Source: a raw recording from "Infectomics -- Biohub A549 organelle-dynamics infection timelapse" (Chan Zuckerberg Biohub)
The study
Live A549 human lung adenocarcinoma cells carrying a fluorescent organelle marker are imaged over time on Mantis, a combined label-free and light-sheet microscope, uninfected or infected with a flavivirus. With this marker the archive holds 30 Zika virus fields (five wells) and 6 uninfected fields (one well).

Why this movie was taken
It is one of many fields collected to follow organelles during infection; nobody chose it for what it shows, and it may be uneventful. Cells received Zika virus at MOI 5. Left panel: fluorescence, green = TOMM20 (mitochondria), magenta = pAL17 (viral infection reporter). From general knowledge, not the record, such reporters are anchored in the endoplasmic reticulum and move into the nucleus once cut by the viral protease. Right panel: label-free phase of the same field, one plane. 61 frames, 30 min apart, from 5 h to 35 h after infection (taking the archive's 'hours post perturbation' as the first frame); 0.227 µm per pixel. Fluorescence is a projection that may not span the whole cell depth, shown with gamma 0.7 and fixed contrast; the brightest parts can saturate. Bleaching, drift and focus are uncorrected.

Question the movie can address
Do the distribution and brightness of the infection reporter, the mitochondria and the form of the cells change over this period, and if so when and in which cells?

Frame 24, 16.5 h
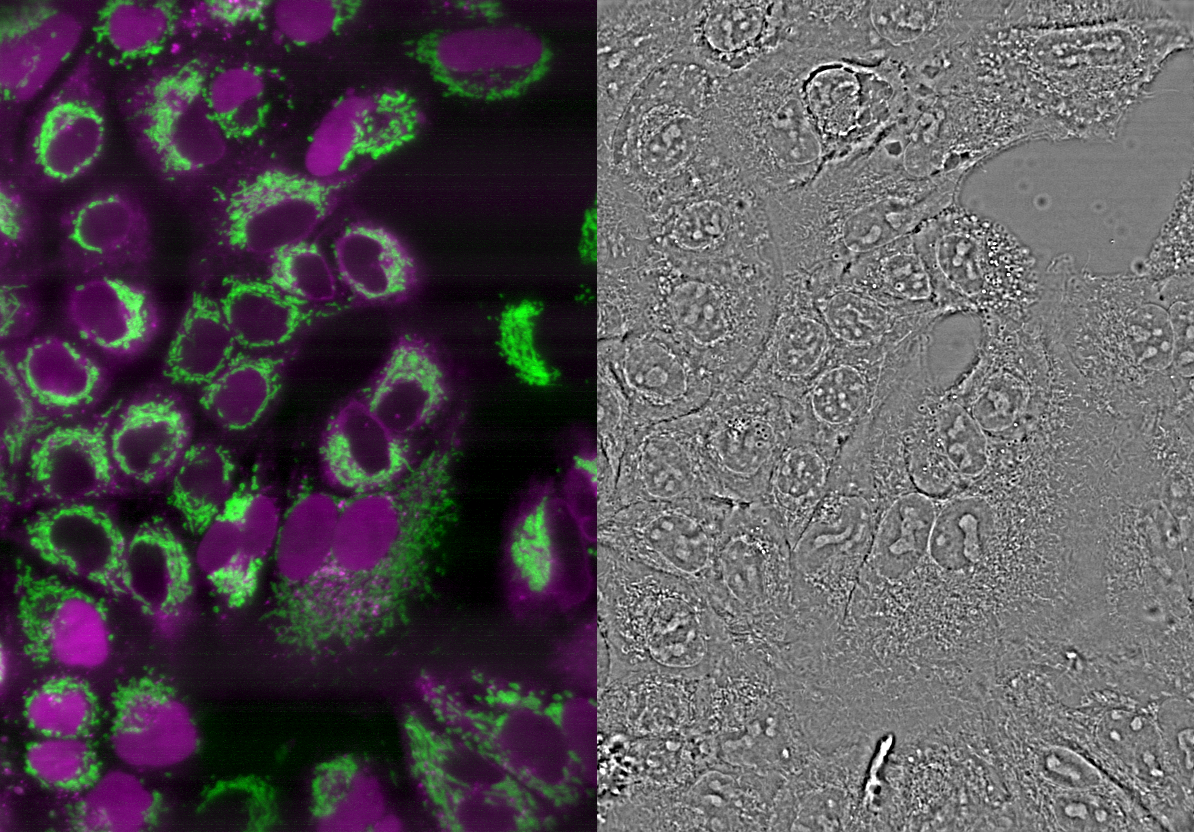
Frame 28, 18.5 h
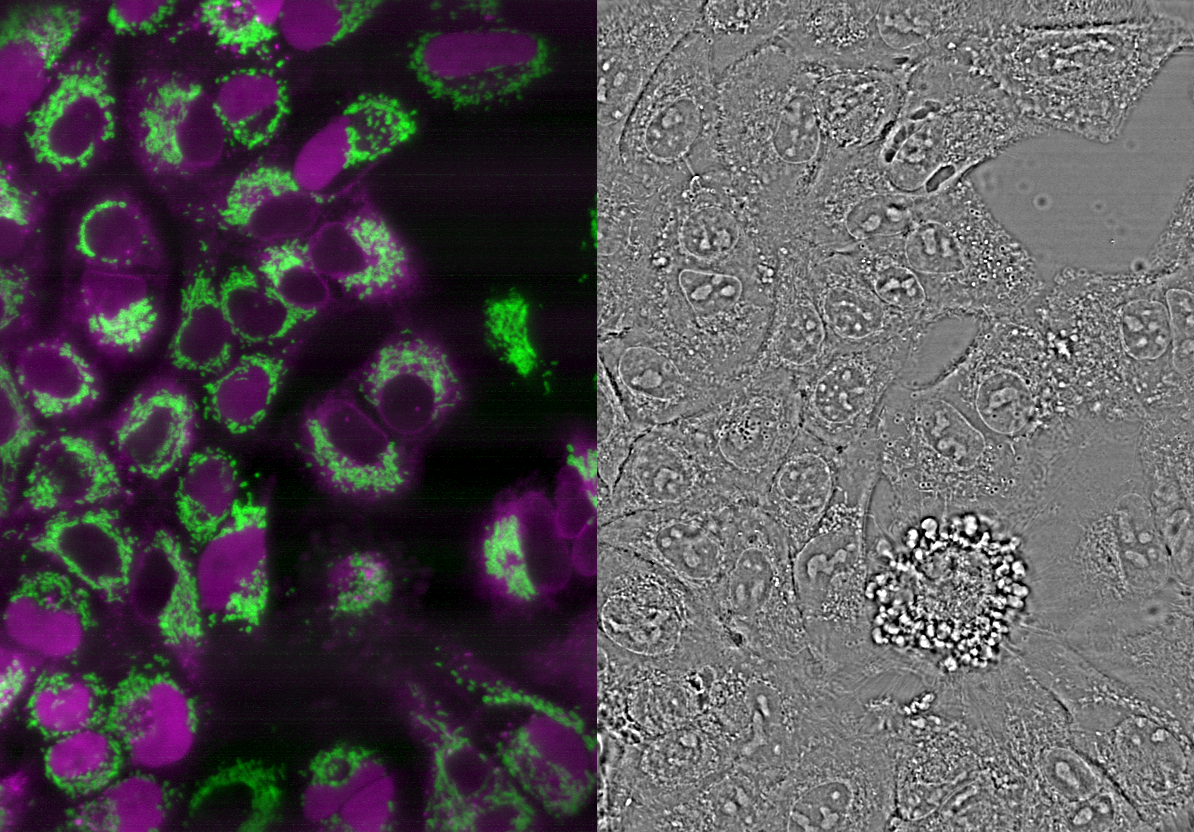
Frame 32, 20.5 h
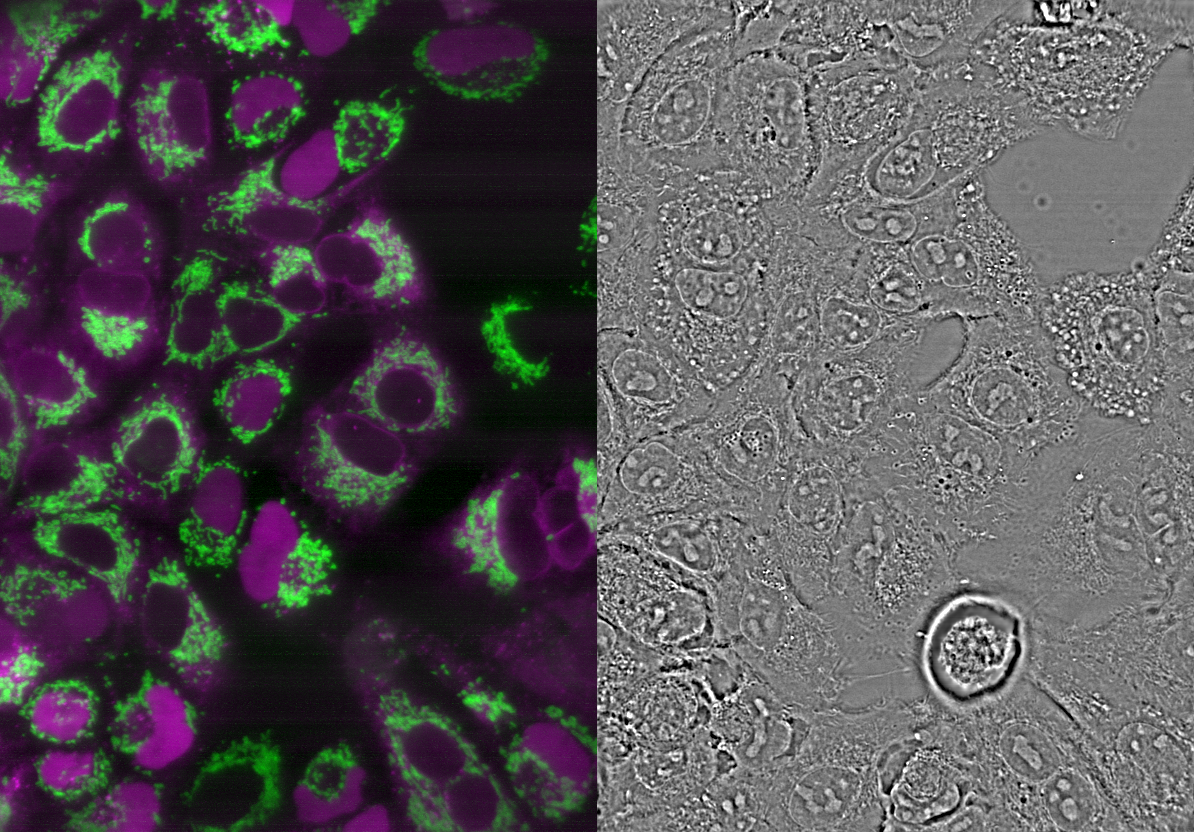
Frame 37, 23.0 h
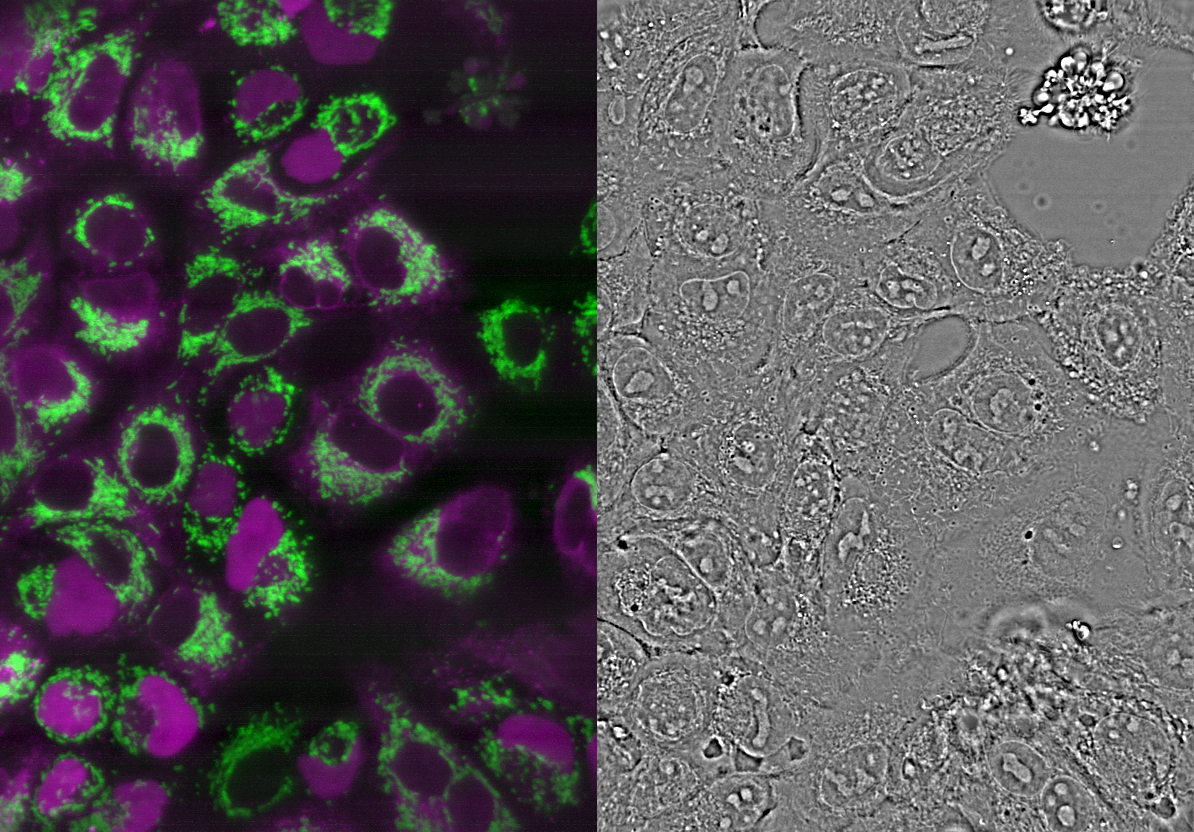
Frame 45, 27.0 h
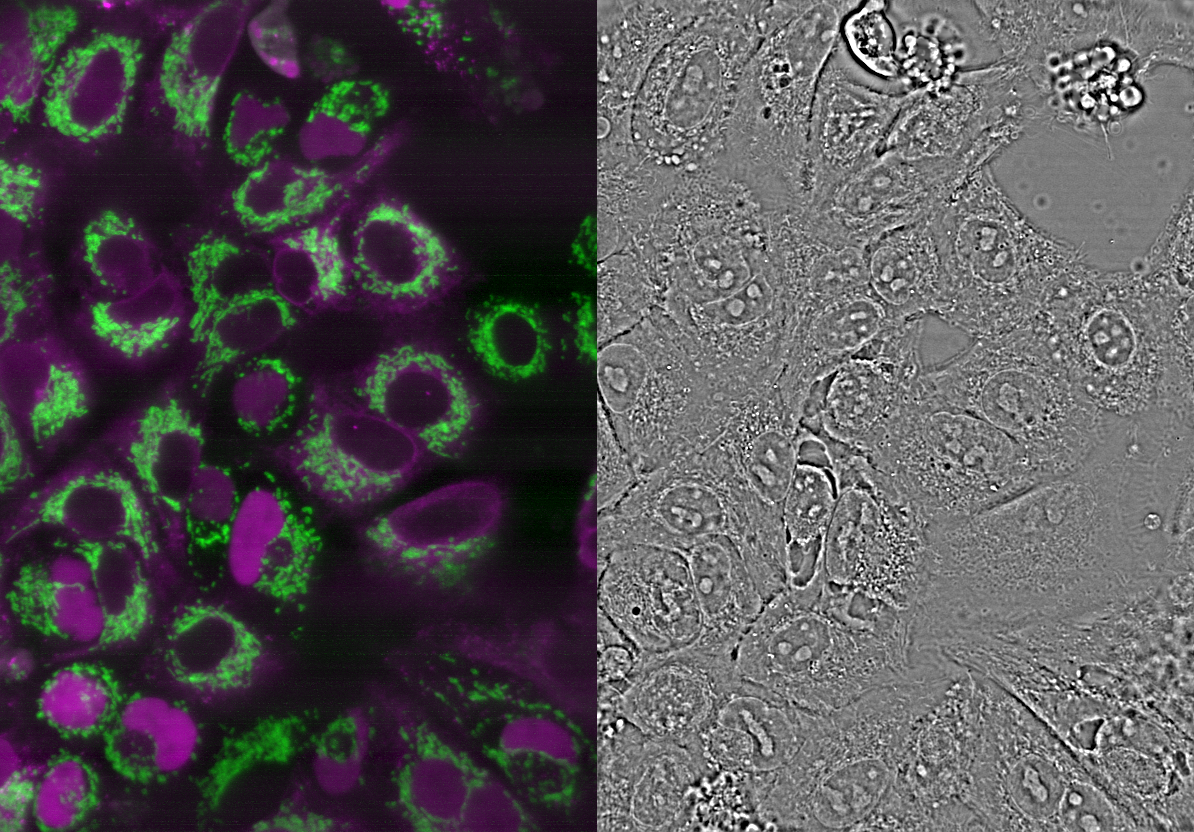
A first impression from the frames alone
Probable sister cells share a moderate-reporter, sparse-mitochondria course and die within about two hours of each other. After the 15.5 h division, two cells flank the mother's position. The upper one fills its nucleus moderately by about 17 h and the lower one visibly later, by about 19.5 h. Both then carry short, separated mitochondria for more than 12 h, unlike the clumped mitochondria of the slender cell, and both collapse near the end, at about 33-33.5 h and 34.5-35 h. If they are sisters, timing of death about 18 h after division may be set by what they inherited (viral load, protease, host state) even though reporter filling was staggered. The shared course is visible; the lineage and the inherited cause are inferred.

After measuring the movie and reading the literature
Infected sister cells die 1.5 hours apart
In one Zika-exposed culture a lung cancer cell divided and its two daughters showed the infection signal about two hours apart and died 1.5 hours apart, but only 3 of 4 scored sister pairs died within 2.5 hours of each other, too few to say that inheritance rather than chance sets the time of death.

The tests that would show inheritance were not passed. No comparison with unrelated cells matched for reporter onset could be made, and the sister count is small: 3 of 4 scored infected pairs died within 2.5 h of each other, and 1 of 4 did not.

What is seen is one clear pair. A cell with a dark nucleus enters mitosis at 15.0 h; at 15.5 h two small nuclei lie in its place. The upper daughter passes a fixed reporter level at 15.7 h, the lower at 17.5 h, and both reach the same plateau. The upper dies at 33.0 h and the lower at 34.5 h, in phase and in loss of nuclear reporter. From that level, death follows after 17.3 and 17.0 h, though the agreement worsens to 0.7 h at one higher threshold. The stagger in filling is thus carried to death rather than erased, in one pair.

Their mitochondria become short and separated by eye, but this is only partly borne out. Area is low in a fixed disc; around the nucleus itself the lower sister comes close to uninfected-looking neighbours at 24.5 h, and the slender cell and another reporter-positive cell are as sparse as the sisters. It is not a sister trait.

In other wells two pairs died about 1 and 2.5 h apart; in a third, one cell died near 31 h while its sister was intact at 35 h. Unrelated infected deaths in the main field lie within 2.5 h in 25-39% of pairs, giving a chance of 0.05-0.17 for 3 or more of 4, from an approximate eye census and a cut-off chosen afterwards. Coincidence is at least as likely as sister likeness. Sisters also remain adjacent, so local exposure is not separated from descent.

Projection and display: projection depth, rounding after mitosis, fading and gamma can shift apparent filling times and mitochondrial area. They are unlikely to have produced the two deaths, which phase shows independently, or the division. The 30-min interval limits each time to about half an hour. Choosing this pair because it looked alike favours agreement.

The record has no paper. Correlated sister death times are established under cisplatin (PMC6299096), sister likeness of death mode in A549 under a toxin (PMC6039982), and per-cell timing of a dengue protease reporter (PMC9640912). What is left as new is one pair in which reporter onset and death were followed in both sisters under Zika virus. The cause is untested: viral load and inherited host state were not measured.

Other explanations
(1) Coincidence among late-clustered infected deaths, about 45%. For: in an approximate eye census of 11 other reporter-positive deaths in this field, 16% of random pairs differ by 1.5 h or less and 25% by 2.5 h or less; after 25 h, 25% and 39%. The unrelated adjoining slender cell died 2.5 h before U, no farther than the B4 sisters. The movie ends at 35 h. Against: order and lag match in this pair.
(2) Neighbour effect (contact with dying cells or shared local exposure), about 10%. For: slender cell, U and L adjoin and die in turn. Against: adjoining cells with dark nuclei live on, and one divides at about 34 h. Not separable from sister likeness, because sisters stay adjacent.
(3) Light damage or projection/focus artefact, under 5%. Neighbours survive the same light; phase and fluorescence agree on both deaths.
(4) Mis-tracked lineage: excluded.
(5) One common death time irrespective of filling: not favoured in this pair, as the lag persists, but one pair cannot exclude it.

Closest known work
Nearest opened: PMC6299096 (passages): HCT116 cells under cisplatin; sister times to death correlate (rho about 0.64, 93 pairs) and proximity does not explain similar sister fates. Same: likeness of sister death times. Differs: drug, no virus, large n.
PMC6039982 (opened, passages): A549 under yessotoxin; sisters tend to die by similar modality. Same cell line; no virus or reporter.
PMC9640912 (opened, passages): ER-anchored DENV protease reporter in U2OS; translocation from about 8 h, half-maximum about 14 h on average, scored per cell. The passages returned do not treat sisters or time of death.
PMC6303304 (not opened, abstract): sister correlations under chemotherapeutic drugs.
PMC5785974 (not opened, abstract): mitochondrial content modulates time to death in HeLa under TRAIL.
PMC12197577 (not opened, abstract): review of live imaging of Flaviviridae.
Left as new: one followed pair with reporter onset and death in both sisters under Zika virus. Six searches returned no paper on this.

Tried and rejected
Missing and not runnable here: onset-matched unrelated pairs (picture budget spent; B2, B3 and further main-field pairs unscored). The slender cell, the one unrelated neighbour traced, has no clean onset: its nucleus is already at 114 or more from 10.5 h, and its crossing-to-death time ranges from 13.8 to 21 h with threshold, so it neither supports nor refutes a special sister interval. The death census is by eye and approximate.
Not specific, not used: bright-blob counts and nucleus/ring reporter ratio; both scored the control too.
Unresolved: a second main-field sister pair, bottom left, born about 15 h, whose cells cannot be separated after about 31 h.
Against my first draft: the nucleus-edge annulus weakened the mitochondrial contrast, and the chance test was weaker than the wording implied.

